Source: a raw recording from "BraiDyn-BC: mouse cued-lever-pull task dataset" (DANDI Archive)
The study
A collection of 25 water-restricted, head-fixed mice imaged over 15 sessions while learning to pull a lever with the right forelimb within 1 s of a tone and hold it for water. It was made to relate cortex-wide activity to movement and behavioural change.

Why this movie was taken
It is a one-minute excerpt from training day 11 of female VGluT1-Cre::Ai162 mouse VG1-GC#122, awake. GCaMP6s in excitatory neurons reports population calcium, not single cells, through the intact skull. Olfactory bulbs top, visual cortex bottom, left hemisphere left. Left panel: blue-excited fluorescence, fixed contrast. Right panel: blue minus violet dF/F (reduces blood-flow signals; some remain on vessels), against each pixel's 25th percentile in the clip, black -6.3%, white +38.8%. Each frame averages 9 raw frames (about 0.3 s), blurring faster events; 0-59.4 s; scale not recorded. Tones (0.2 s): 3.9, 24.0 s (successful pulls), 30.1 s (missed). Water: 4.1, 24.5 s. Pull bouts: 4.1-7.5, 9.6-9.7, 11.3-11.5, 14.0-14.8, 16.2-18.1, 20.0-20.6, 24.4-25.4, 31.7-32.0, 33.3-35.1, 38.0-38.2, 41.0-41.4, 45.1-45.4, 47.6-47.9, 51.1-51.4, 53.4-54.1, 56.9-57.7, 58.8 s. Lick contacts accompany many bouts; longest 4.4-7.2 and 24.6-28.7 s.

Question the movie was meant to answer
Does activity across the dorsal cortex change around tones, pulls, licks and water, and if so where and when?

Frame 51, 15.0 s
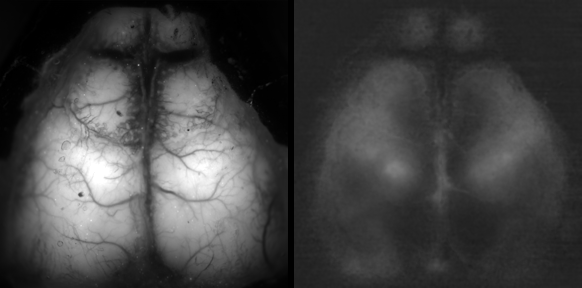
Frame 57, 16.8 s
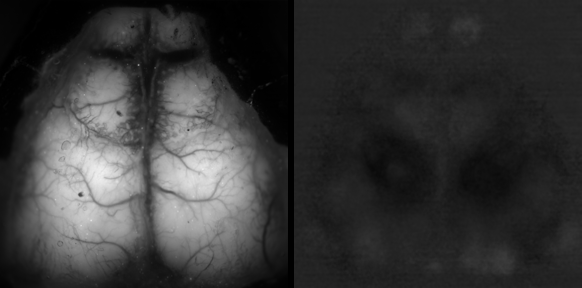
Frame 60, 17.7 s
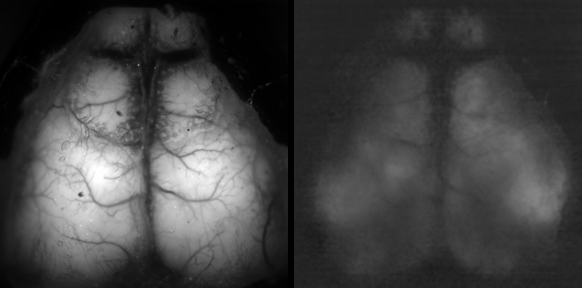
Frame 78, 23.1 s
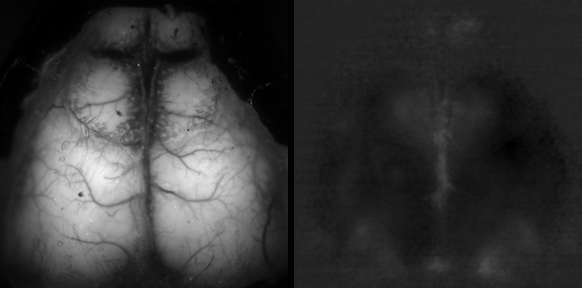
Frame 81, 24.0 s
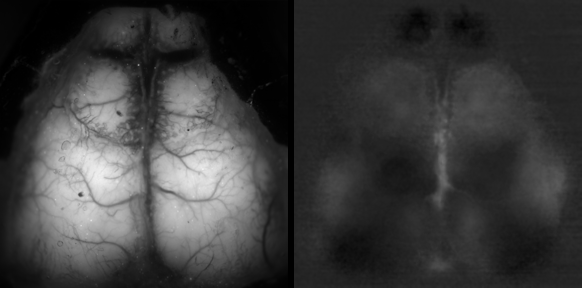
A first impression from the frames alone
A separate class of posterior bursts without a logged cause. Seen: visual cortex jumps to over 30% near 8.1 s, to the display maximum at 31.5 s and to about 20% with a stronger right core at 44.7 s. Frontal cortex rises much less and limb cortex stays low. The relation to pulling differs: after release, near pull onset, and 0.4 s before a pull. The background logs no visual stimulus. Inference: light change, eye movement, arousal or a posterior discharge could each cause it. Previously described hypersynchronous events in other lines were infrequent or small in visual cortex, so that label fits less well. Size changes from nearly symmetric to right-biased.

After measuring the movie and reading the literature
Sudden visual-cortex bursts in a mouse in darkness
Three times in one minute the back of this mouse's cortex lit up by about 15-40% within 0.3-0.6 s although no visual stimulus is logged and the task was run in darkness; similar bursts occur in two other recordings of the same mouse, but what causes them was not tested.

The cause of these bursts is untested: eye video, 30 Hz frames, ambient light and LFP were not available here. What is seen is solid. Visual cortex in this mouse fires three large bursts in one minute (3 of 3 confirmed). The first lifts both hemispheres by 30 points within one 0.3 s frame; the second by about 25 on the left and at least 37 on the right, where the display clips; the third rises over two frames by about 15 and 25. Frontal cortex changes by at most 3.5 points.

Averaging, baseline choice or excerpting did not create them. Averaging nine frames can only blunt a jump, a fixed baseline cannot make one, and the raw blue signal jumps by itself while the recovered violet does not. Averaging does hide true width, spread and order within 0.3 s, and one minute says little about rate. Background is an imperfect control: uncorrected blue there rose 1.2 and 6.3 points, probably scattered fluorescence.

No visual stimulus was given and the box was dark, apart from infrared lamps. Yet all three bursts lie within 1 s of a logged pull or lick, and at 31.5 s the frame overlaps both, so 'without a logged cause' is not the same as 'unrelated to behaviour'.

Brief posterior bursts recur in 2 of 5 other movies, both of this mouse, including rest before lever training. None of 3 other mice shows a clear one. The claim therefore covers one mouse.

Whether they form a separate class is undecided. Of 25 sharp events, 3 are mixed, and decays overlap; but decay is indicator-limited, and in the main clip 0 of 10 events are mixed. Spread to frontal cortex follows 1 of 7 posterior events. The rightward growth is not a fixed feature, since symmetric, left-biased and left-only events occur.

I favour internally generated synchrony (0.55, inferred), split between quiet-state activity and interictal-like discharge. Low movement accompanies sharp events overall (p 0.007, not independent), but not the posterior ones alone (p 0.059). Saccades are a serious rival because V1 responds to them without retinal input.

The nearest known paper opened, Steinmetz 2017, describes brief large flashes that are mainly antero-lateral and nearly always symmetric. New here is only their posterior, often asymmetric site in one mouse of a line absent from its table. The source paper reports no aberrant brief, large activity; these clips are a reason to re-check this mouse, not a refutation.

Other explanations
1. Quiet-wake or drowsy synchronous event (0.30, counted inside the main reading). FOR: 22 sharp events with load data fall in low-movement bins (mean percentile 0.35, one-sided p 0.007; events not independent, several tests, no correction). AGAINST: the 7 posterior events alone give 0.33, p 0.059; bins are 2 s; 3 of 3 main events are within 1 s of a pull or lick.
2. Interictal-like discharge (0.25): see best explanation.
3. Saccade or lid movement (0.22). FOR: V1 responds to saccades in retina-silenced mice, and head-fixed saccades occur about 3 per min. AGAINST: size, spread to posterolateral cortex, variable laterality. Untested: eye video not available here.
4. Movement or arousal transition (0.12). FOR: all three are close to lever or lick events, and visual activity tracks load at rest (r 0.66). AGAINST: r -0.05 in the main movie; those rest rises last 2-3 s.
5. Light reaching the eye (0.08). AGAINST: dark box and light shield, asymmetric and left-only variants. FOR: a 910 nm LED in front of the mouse was set to control pupil size, constant within a session, alongside 850 nm arrays; a brief leak blocked by the emission filter would leave no trace.
6. Imaging or correction artefact (0.03): no violet or motion jump of matching size, and the raw blue jumps by itself.

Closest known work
Nearest, opened: PMC5604087 Steinmetz 2017. Same: brief >10% widefield flashes in GCaMP6 lines, set apart in prominence-width plots. Differs: mainly antero-lateral, visual cortex usually spared, smaller or infrequent but occasionally involved, nearly always symmetric, LFP-verified. Ai162 is not in its table; Slc17a7-Cre;Ai95 0/7, Slc17a7;Camk2a-tTA;Ai93 1/5. Left as new: visual-dominant, often asymmetric brief bursts in one VGluT1-Cre::Ai162 mouse, without proof that they are the same phenomenon.
Also opened: PMC5550430 Rossi 2017, drug-induced focal V1 interictal events, median 0.5 s, synchronous across visual areas. PMC6510533 Shimaoka 2019, ongoing bilateral fluctuations, less bilateral in monocular V1; ordinary fluctuations may explain the variable asymmetry. PMC9534749 Miura & Scanziani 2022, non-visual saccade responses in V1 neurons. PMC12307678 (source), reports no aberrant activity.
Abstracts only: PMC7096182, PMC9876570, ripple-related cortical activity centred on retrosplenial cortex. Not opened: Daigle 2018, PMC6086366, cited by the source on this very point, so prior report in Ai162 is not excluded.

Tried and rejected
Matching violet jump: none. Motion: at most 0.16 px. Background check: weak, because of damping; uncorrected background rises up to 6.3 pp at f106. Separate class by kinetics: not shown, but the test cannot discriminate, and topography within the main clip does separate (0 of 10 mixed). Growing right bias as a fixed feature: contradicted by a symmetric event, one left-only and one left-biased event in this mouse. Prior limb or bulb state as trigger: inconsistent (limb percentile 91, 12, 27; bulb 55, 0, 26). Low movement before posterior bursts: not significant. Posterior-to-frontal spread: 1 of 7. Hemisphere lead: not testable at 0.3 s. Other visual peaks in the main clip (18.3, 25.8, 37.5, 51.3 s) are smaller, 9.5-16.3, and FWHM 0.95-2.29 s. One literature search could not be run.

